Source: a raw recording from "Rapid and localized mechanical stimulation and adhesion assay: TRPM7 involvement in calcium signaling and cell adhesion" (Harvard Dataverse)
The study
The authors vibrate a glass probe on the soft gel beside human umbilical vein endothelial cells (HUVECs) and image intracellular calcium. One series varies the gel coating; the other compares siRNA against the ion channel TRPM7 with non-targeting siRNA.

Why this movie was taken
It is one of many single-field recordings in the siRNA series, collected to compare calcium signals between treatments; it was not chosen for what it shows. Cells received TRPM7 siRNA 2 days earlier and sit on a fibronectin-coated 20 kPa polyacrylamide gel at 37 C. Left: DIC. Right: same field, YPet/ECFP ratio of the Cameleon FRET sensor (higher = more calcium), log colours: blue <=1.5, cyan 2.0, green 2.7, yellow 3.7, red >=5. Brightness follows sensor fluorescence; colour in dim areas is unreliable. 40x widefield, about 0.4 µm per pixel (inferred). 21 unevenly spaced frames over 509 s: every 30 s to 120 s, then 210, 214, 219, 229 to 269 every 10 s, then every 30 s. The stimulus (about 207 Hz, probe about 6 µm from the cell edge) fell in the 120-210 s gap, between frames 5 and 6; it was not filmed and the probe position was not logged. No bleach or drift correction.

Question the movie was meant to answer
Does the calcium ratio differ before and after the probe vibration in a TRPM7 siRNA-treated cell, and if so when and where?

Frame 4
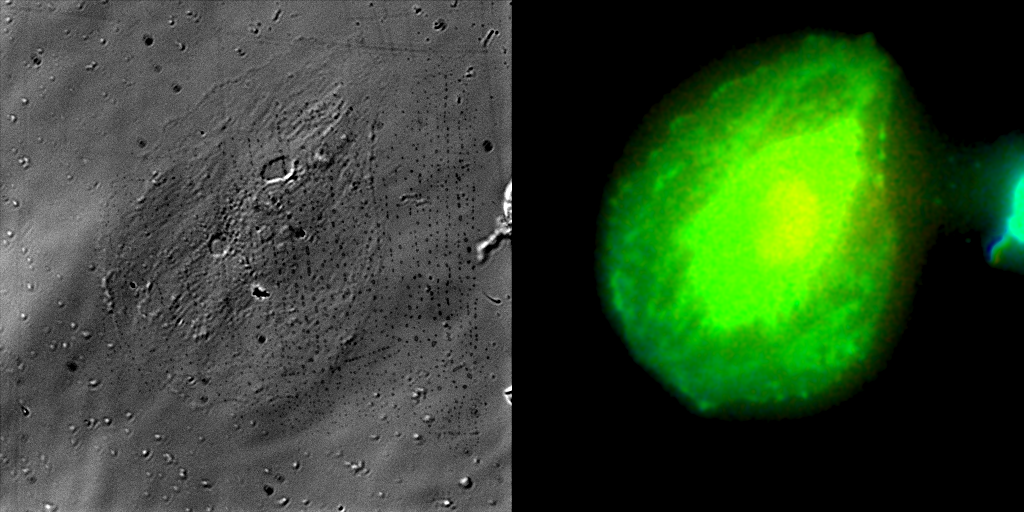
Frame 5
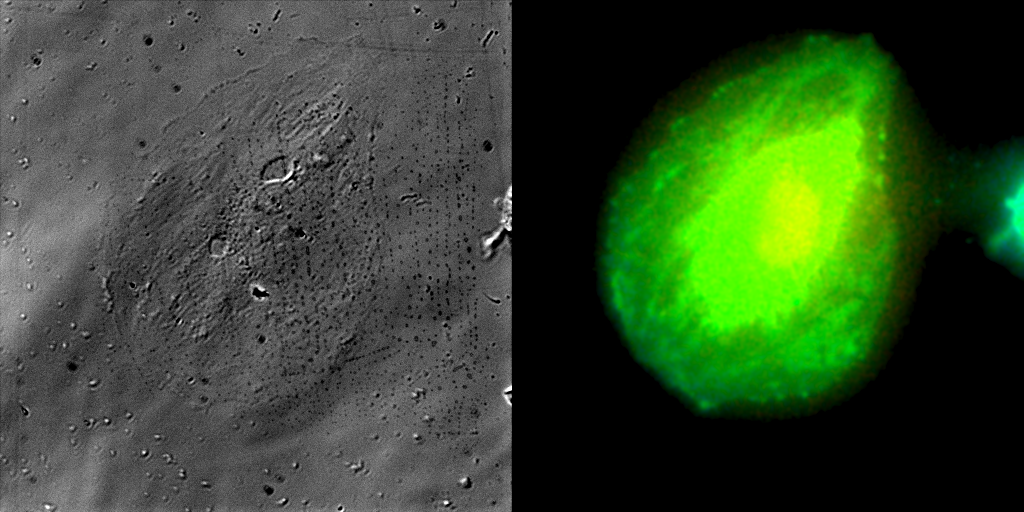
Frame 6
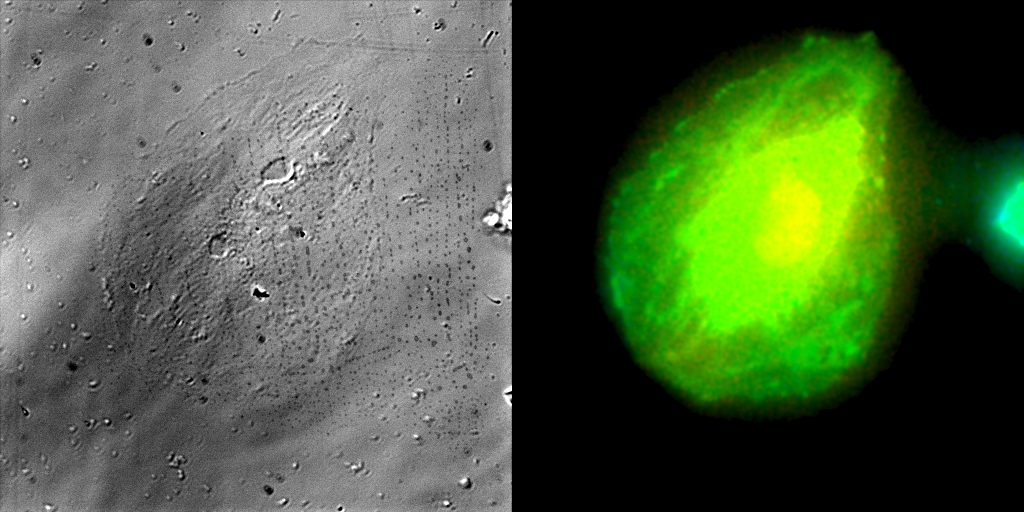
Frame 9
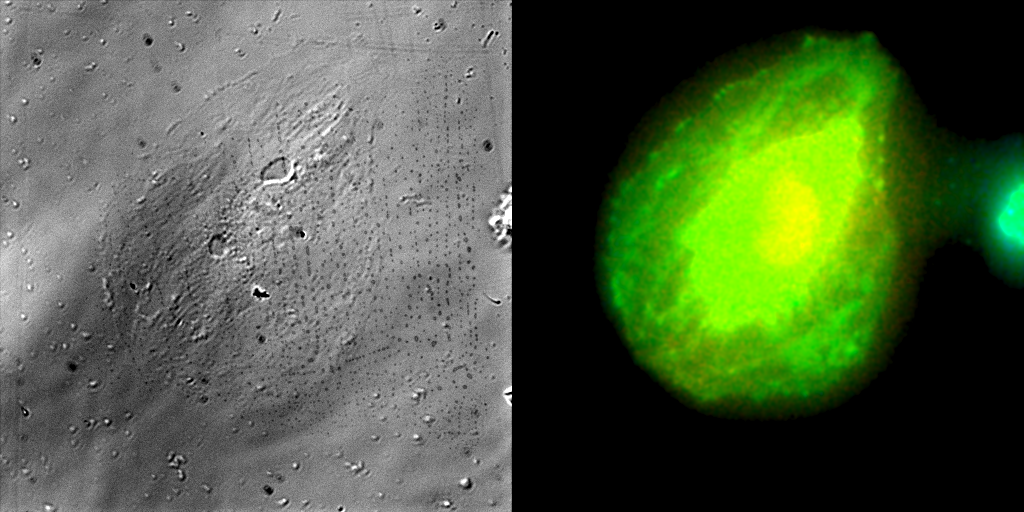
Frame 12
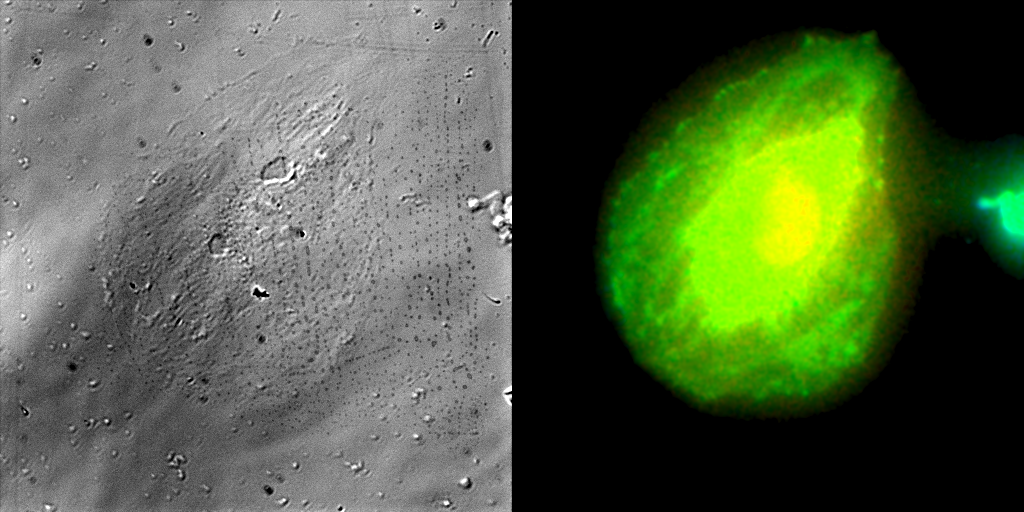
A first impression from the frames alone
Calcium response confined to one stretch of margin, spreading at about diffusion speed and never becoming cell-wide. Seen: this margin rises from about 2.6 at 120 s to 3.1 at 210 s, strengthens to nearly 3.3 at 214-219 s, spreads along the edge at about 1.5 µm/s (earlier measurement), then fades, while the nucleus and cell body follow only their slow creep. Inference: calcium entering at a mechanically loaded edge with little ER amplification would look like this. TRPM7 loss is one possible reason for weak amplification and a weak stimulus is another. A margin thickening as it retracts could also raise the ratio, because thin areas read low. But the signal falls again while the tip keeps drawing in, which argues against thickness alone.

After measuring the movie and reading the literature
Calcium rise stays near the disturbed cell edge
After a probe shook the gel beside one edge of a blood-vessel cell, calcium rose mainly along that edge, as it did at one side of the cell in 7 of the 8 stimulations checked including one control cell, which is the usual response in this assay, although in this cell alone the signal clearly kept building after filming resumed.

The deciding tests cannot be run here: no raw channel images, no calcium-free or blocker movies, no film of the vibration. What follows is therefore about where and when the sensor ratio rose; calcium entry as its source is inference.

The first reader saw a real event. Across the stimulus gap the ratio rose at the lower-left margin and nowhere else to a comparable degree. The local median went from 2.54 to 2.97 and then 3.21, with a peak excess some twenty times baseline noise. Debris directly outside this margin shifted in the same gap. In the other movies I did not locate the probe independently.

An artefact is unlikely. The movie is a single-plane widefield view with light smoothing (1.5 px), far finer than a 43 µm patch. Drift is small. Brightness rose 8%, which predicts under 1% in ratio, against 23% seen. The display does not say which channel sets brightness, so opposite channel changes are not proven.

Confinement is the rule in what I counted: 7 of 8 stimulations, 5 of 6 cells. That includes all four TRPM7-siRNA cells and one of two non-targeting cells; the exception is dim and noisy. TRPM7 loss is thus not required for confinement, but these numbers cannot exclude a contribution. This cell passes the laboratory's rule narrowly unless the pre-stimulus creep is removed, and its far third did rise 1-2%.

The diffusion reading needs correcting. The patch widened from 43 to 53 µm in 9 s and then nearly stopped, but its summed excess also doubled. Passive spreading from frame 6 fits poorly; a source lasting some 4-9 s with D of 5-12 µm²/s fits to about baseline noise. Either calcium kept arriving after the probe lifted, or frame 6 caught the rise in progress. The 1.5 µm/s is a one-sided threshold speed. Fading is partial: about 30% of the excess remains at the end.

The source paper says that most cells respond near the probe and more weakly farther away. The same laboratory's 2011 paper sorted responses into local and global, found that most needed outside calcium, and found that emptying stores or blocking PLC made most local. The confinement and the proposed mechanism are therefore already published; the mechanism is untested in this cell.

What is left is a slow build-up and a long tail beside a retracting tip, in one of eight stimulations, with unlogged timing and a creeping baseline. I score the finding real, ordinary and already in the source paper.

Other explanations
1. Thickness or focus artefact of tip retraction (about 5%). For: tip at 105-110 deg drew in 3-4 px over the gap and up to 11 px by 509 s; far brightness also stepped up 4%, so some focus change is possible. Against: slope of ln ratio on ln brightness is 0.03-0.11, so 8% brightness predicts under 1% in ratio, not 23%; deep pixels agree.
2. Background subtraction or bleaching (about 3%). May underlie the creep, which began before the stimulus; cannot readily make a one-sided patch of brightness 88-174 of 255.
3. Confinement caused by TRPM7 loss (about 7%). For: 4 of 4 versus 1 of 2 local. Against: the local non-targeting cell; one TRPM7 cell gave 0.08, 0.85 and 0.35 ln excess in three stimuli, so stimulus delivery or cell state varies greatly.
4. Membrane damage with entry and resealing (about 12%, overlaps the main explanation). For: tip retraction, build-up and long tail. Against: small amplitude, no obvious sensor loss.
5. Local store release (about 25%, overlaps). For: total signal doubles after filming resumes. No pharmacology in the movies opened.

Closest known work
PMC4422584 (opened): same dataset, cells and stimulus; states the local response. It does not give spread, width or persistence in the text read.
PMC3203865 (opened, passages by search): same laboratory, HUVECs, Cameleon, gel vibration. Global versus local rule; controls 80% global, 20% local; EGTA abolishes most; Gd3+, thapsigargin, U73122 and ML-7 make most local. Differs: lateral probe inserted 25 µm into the gel, no TRPM7 siRNA, no spread measurement in the passages read.
PMC8429465 (abstract opening only, not opened): TRPM7-agonist calcium influx at membrane microdomains; different stimulus and scale.
Left as new: only the build-up and long tail, in one cell.

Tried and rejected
Drift or retraction as cause: too small. A 1.5 µm/s wave speed: threshold-dependent and partly amplitude growth. My earlier reading that widening alone measures diffusion: withdrawn, because total signal doubles and a source-free model fits poorly. A first simulation was numerically unstable at high D and is not used. Second shoulder at 329 s: about 0.02 ln, not claimed. Confinement as specific to TRPM7 loss: not required, but untestable with 4 against 2 cells. Mask threshold: far/near hardly changes across 15-60. Seven literature searches found nothing closer than this laboratory's two papers.

